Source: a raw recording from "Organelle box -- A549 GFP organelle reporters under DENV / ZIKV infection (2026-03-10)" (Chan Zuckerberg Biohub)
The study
Live A549 human lung adenocarcinoma cells, each well carrying one GFP-tagged organelle marker, were imaged in 3D on a spinning-disk confocal in two uninfected wells, a dengue-virus well and a Zika-virus well. The collection allows organelle markers and label-free cell appearance to be compared across these conditions over time.

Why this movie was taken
It is one of 16 fields of the dengue well (C5) with GFP-tagged G3BP1, a marker for stress granules. Left: GFP, the archive's maximum projection, which may not span the cells' whole depth. Right: label-free phase, one plane, reconstructed from brightfield. There are only 4 frames, at 0, 6, 12 and 18 h after the first; filming began a few hours after virus was added, exact delay and dose not given. Scale 0.353 µm per pixel. GFP is shown with gamma 0.7 and fixed contrast; the brightest parts can saturate. No channel reports which cells are infected. Bleaching, drift and focus are uncorrected, and cells can move, divide or detach unseen between frames. Fields of one well may overlap and are not independent replicates. The field was not chosen for what it shows.

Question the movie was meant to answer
Does the distribution or brightness of GFP-G3BP1, or the appearance of the cells in phase, change over 18 h in the virus-exposed well, and if so, in which cells and when?

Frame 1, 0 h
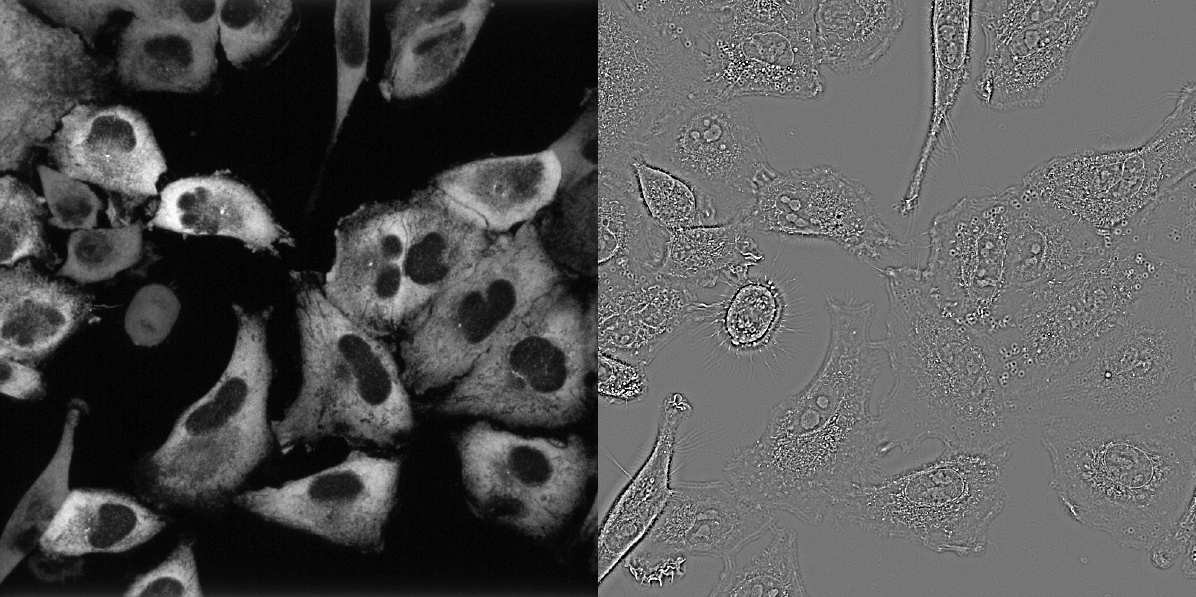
G3BP1 in these A549 lung carcinoma cells is dispersed through the cytoplasm, the state expected when translation is running and few stalled mRNAs are available. From other work, when stress kinases such as PKR phosphorylate eIF2α, ribosomes run off their mRNAs, and G3BP1 binds the exposed RNA and condenses into stress granules. Dengue makes double-stranded RNA, a PKR trigger, while replicating on remodelled ER, yet it often suppresses granule assembly [PMC5225315], and its noncoding RNA can bind G3BP1 [PMC4081823]. The movie asks which tendency shows here, without a marker of which cells are infected.

At this first time point, hours after virus addition, G3BP1 fills the cytoplasm and is largely excluded from nuclei, with fine dark gaps where organelles or fibres probably displace it. Brightness differs several-fold between cells, probably from expression level and thickness. Several cells hold a few tiny bright specks beside the nucleus; uninfected cells in the same collection have them too, so they are an ordinary feature of this line and not a stress-granule response. Most cells are spread and attached, some with lobed or multiple nuclei, as is common in this line. One rounded cell, still tethered by radiating retraction fibres, is in mitosis, probably anaphase: its nucleus has broken down, G3BP1 fills the whole cell, and two separate dark bands mark where the parting chromosome sets exclude it.

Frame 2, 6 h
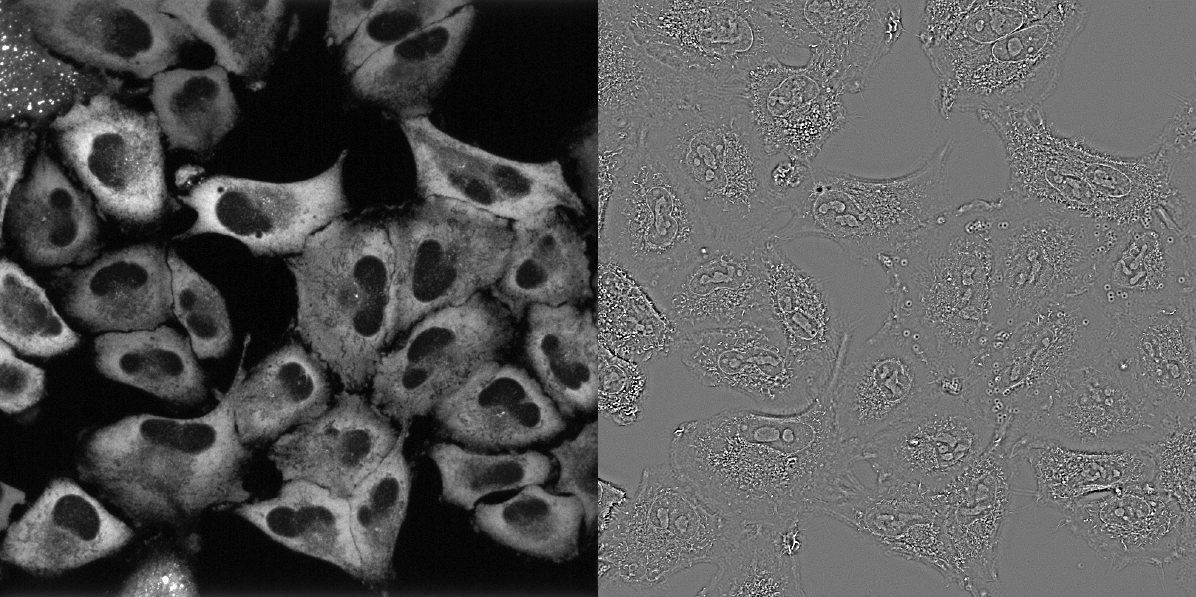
G3BP1 has condensed in a small minority of cells. The large, spread cell in the upper-left corner, evenly filled at 0 h, now carries dozens of bright puncta roughly a micrometre across, and a cell cut off by the bottom edge holds finer specks with a few larger clumps. In the corner cell their number and size fit stress granules, unlike the few perinuclear specks seen earlier, which persist elsewhere. Neighbours stay diffuse, so the response is cell by cell. This fits the threshold-like condensation known from other work, in which G3BP1 assembles once enough ribosome-free mRNA accumulates. PKR sensing viral RNA is a plausible trigger: cells in fields from the uninfected wells show no such granules at this time. Infection is still unmarked, and another stress in this well could do the same.

The rest of the layer looks healthy: cells have spread, closed gaps and formed more contacts. The rounded cell is gone and flat cells occupy its place; having been in apparent anaphase at 0 h, it very probably finished dividing and its daughters spread, though the 6 h gap hides the event. One small blebbed fragment may be a dying cell's remnant.

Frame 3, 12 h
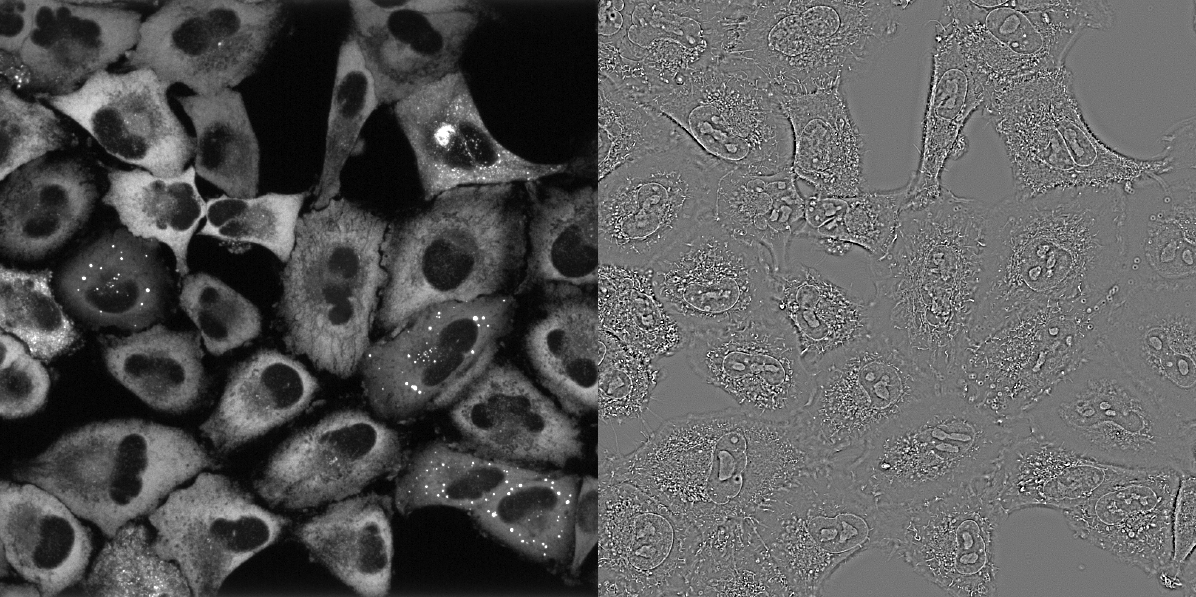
G3BP1 condensation has spread to more cells and remains cell-autonomous. At least four cells that were diffuse at 6 h now carry discrete round granules about a micrometre across: one left of centre, one right of centre, and a touching pair at lower right. In all four the cytosol between granules is smoother and roughly a fifth to a third dimmer than at 6 h, a larger fall than in the field as a whole, consistent with G3BP1 moving from the soluble pool into granules, though flattening or lower expression could contribute.

Other cells show different textures. A cell at the left edge and the one at the bottom edge are peppered with fine bright specks smaller than these granules. The binucleate cell at upper right, nearly diffuse at 6 h, has a mass about 6 µm wide beside its nuclei plus finer specks. A mass this large, beside the nucleus, could be G3BP1 gathered on virus-modified membranes, fused granules or an aggregate.

Of the granule-rich cell in the upper-left corner, at most a small cluster at the field edge remains; it may have dissolved its granules or moved out. Staggered onset fits asynchronous infection reaching a PKR threshold, but infection remains unmarked.

Granule-bearing cells stay spread and attached in phase, so condensation is not simply a sign of death. Growth continues: one strongly expressing cell has apparently been replaced by two smaller, equally bright neighbours, probably daughters.

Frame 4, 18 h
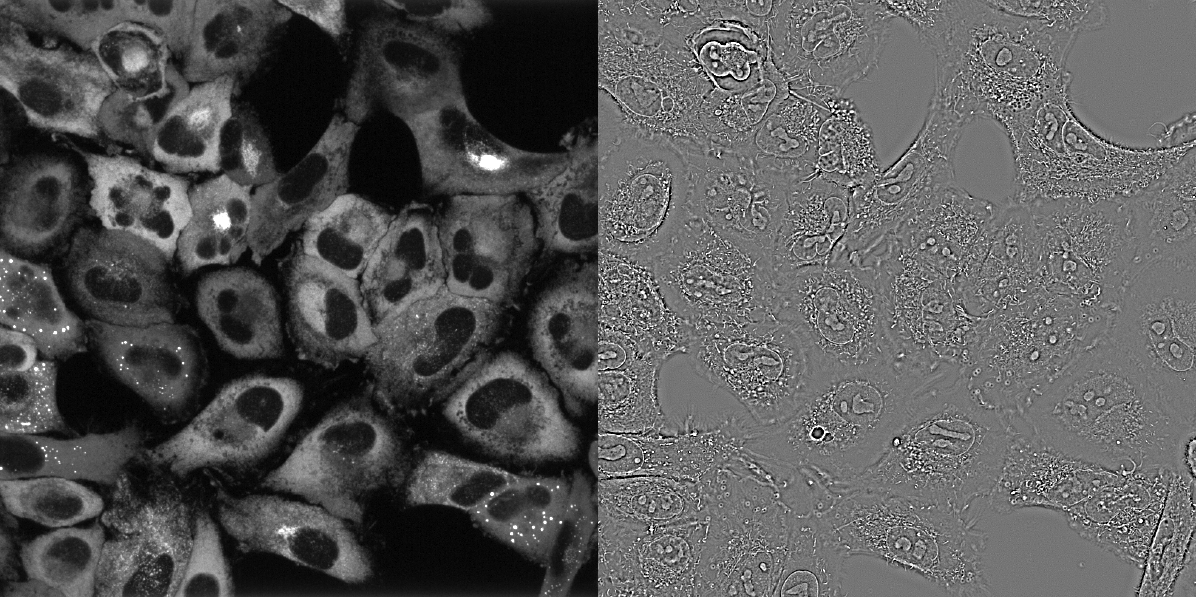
G3BP1 condensates are remodelling, some granules dissolving while others form, and accumulations beside nuclei have become common. Three of the four cells with round granules at 12 h, those left and right of centre and the left member of the lower-right pair, have lost nearly all of them and now hold fine specks. In the last two the cytosol is brighter again, which fits release to the soluble pool; the left-of-centre cell has not brightened. Only the right member of the pair keeps many granules. Meanwhile the formerly diffuse neighbour below the left-of-centre cell, three cells at the left edge and a thin cell beside the pair carry discrete granules. One of the left-edge cells was finely speckled at 12 h, so fine specks can accompany assembly as well as dissolution. In hepatitis C infection, granules come and go as eIF2α is phosphorylated and dephosphorylated [PMC4996823], and sporadic oscillating granules were reported in dengue-infected Huh7 cells [PMC5225315]; six-hour sampling cannot show whether these cells cycle or the virus has suppressed their granules.

The upper-right binucleate cell keeps one dense mass beside its nuclei while its fine specks fade. A multinucleate cell, two cells at upper left and one near the bottom have gained similar bright, ragged masses about 4–7 µm across, and several central cells have fainter, smooth patches there. Their position fits the perinuclear ER where flaviviruses replicate; in Zika-infected Huh7 cells G3BP1 gathers with viral double-stranded RNA [PMC6613768]. An aggregate remains possible.

Smaller cells, probably daughters, now occupy the place of large ones near the centre. One rounded, refractile cell at upper left has a G3BP1-bearing rim around a darker interior and a bright central mass, unlike the even signal of a mitotic cell; it is probably dying or engulfed by a neighbour. Most granule-bearing cells remain attached.

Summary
G3BP1 is an RNA-binding protein that stays soluble while mRNAs are being translated. From other work, it condenses with ribosome-free mRNA into stress granules when eIF2α phosphorylation stalls initiation, and disperses when translation recovers. At 0 h it was diffuse in the cytoplasm of nearly every cell, with only the rare perinuclear specks that uninfected cells also have. By 6 h one spread cell held many granules and another, at the field edge, held specks and clumps. By 12 h four other cells had round granules about a micrometre across and dimmer cytosol between them, while a few cells were finely speckled. By 18 h three of those four had exchanged granules for fine specks, one kept them, and five others had newly visible ones. Condensation was therefore staggered, apparently reversible and confined to a minority. Separately, a dense mass formed beside the nuclei of one cell by 12 h and of at least five by 18 h. The layer kept filling in, with one cell in apparent anaphase at 0 h, and granule-bearing cells stayed attached. Viral RNA sensed by PKR is a plausible trigger, but not shown; in dengue-infected Huh7 cells PKR was activated without eIF2α phosphorylation or granules [PMC5225315].

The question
Yes for G3BP1 distribution: it is diffuse at 0 h, condensed in about two cells at 6 h, in round granules in four at 12 h and about six at 18 h, in different cells over time, with perinuclear masses added from 12 h. Four fields from the two uninfected wells show neither granules nor masses at any of the four times, and a second field of the dengue well shows both from 12 h. The change therefore goes with the virus-exposed well, although that is one well, its fields are not independent, and infection is unmarked in each cell. Brightness changes are less secure: cytosol dimmed by about a fifth to a third in the four granule-forming cells at 12 h and rose again in two by 18 h, but typical cell brightness also fell about a sixth here and about a tenth in uninfected fields, so bleaching or flattening contributes. In phase, cells become more crowded, and no consistent change marks granule-bearing cells; one refractile cell at 18 h is probably dying or engulfed. Six-hour gaps hide granule lifetimes and some cell identities.

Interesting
1. The touching granule-bearing pair at lower right may be sisters: one cell lay there at 0 h and two by 6 h. Both had granules at 12 h, but only one did at 18 h. Shared infection or inherited stress-kinase levels could synchronize onset while clearance varies from cell to cell. Low confidence; test with frequent imaging, lineage tracking and a viral RNA reporter.

2. Three of four cells lost their round granules within 6 h and became finely speckled. This could be oscillating eIF2α signalling, or viral suppression as replication proceeds, with G3BP1 bound to viral RNA; dengue RNA does colocalize with G3BP1 in Huh7 cells [PMC4081823]. Loss of granules is fairly likely, its cause unknown; test with imaging every few minutes, PKR knockout, and NS3, viral RNA and phospho-eIF2α staining.

3. Masses beside nuclei, about 4–8 µm across, appeared by 12 h and were widespread at 18 h. Overexpression alone is a weak explanation, because even the brightest uninfected cells lack them. They could be G3BP1 gathered at viral replication sites, as reported for Zika [PMC6613768], or aggresomes provoked by infection. Moderate confidence that they differ from ordinary granules; test with cycloheximide, which dissolves stress granules, photobleaching recovery, and vimentin, centrosome and dsRNA staining.

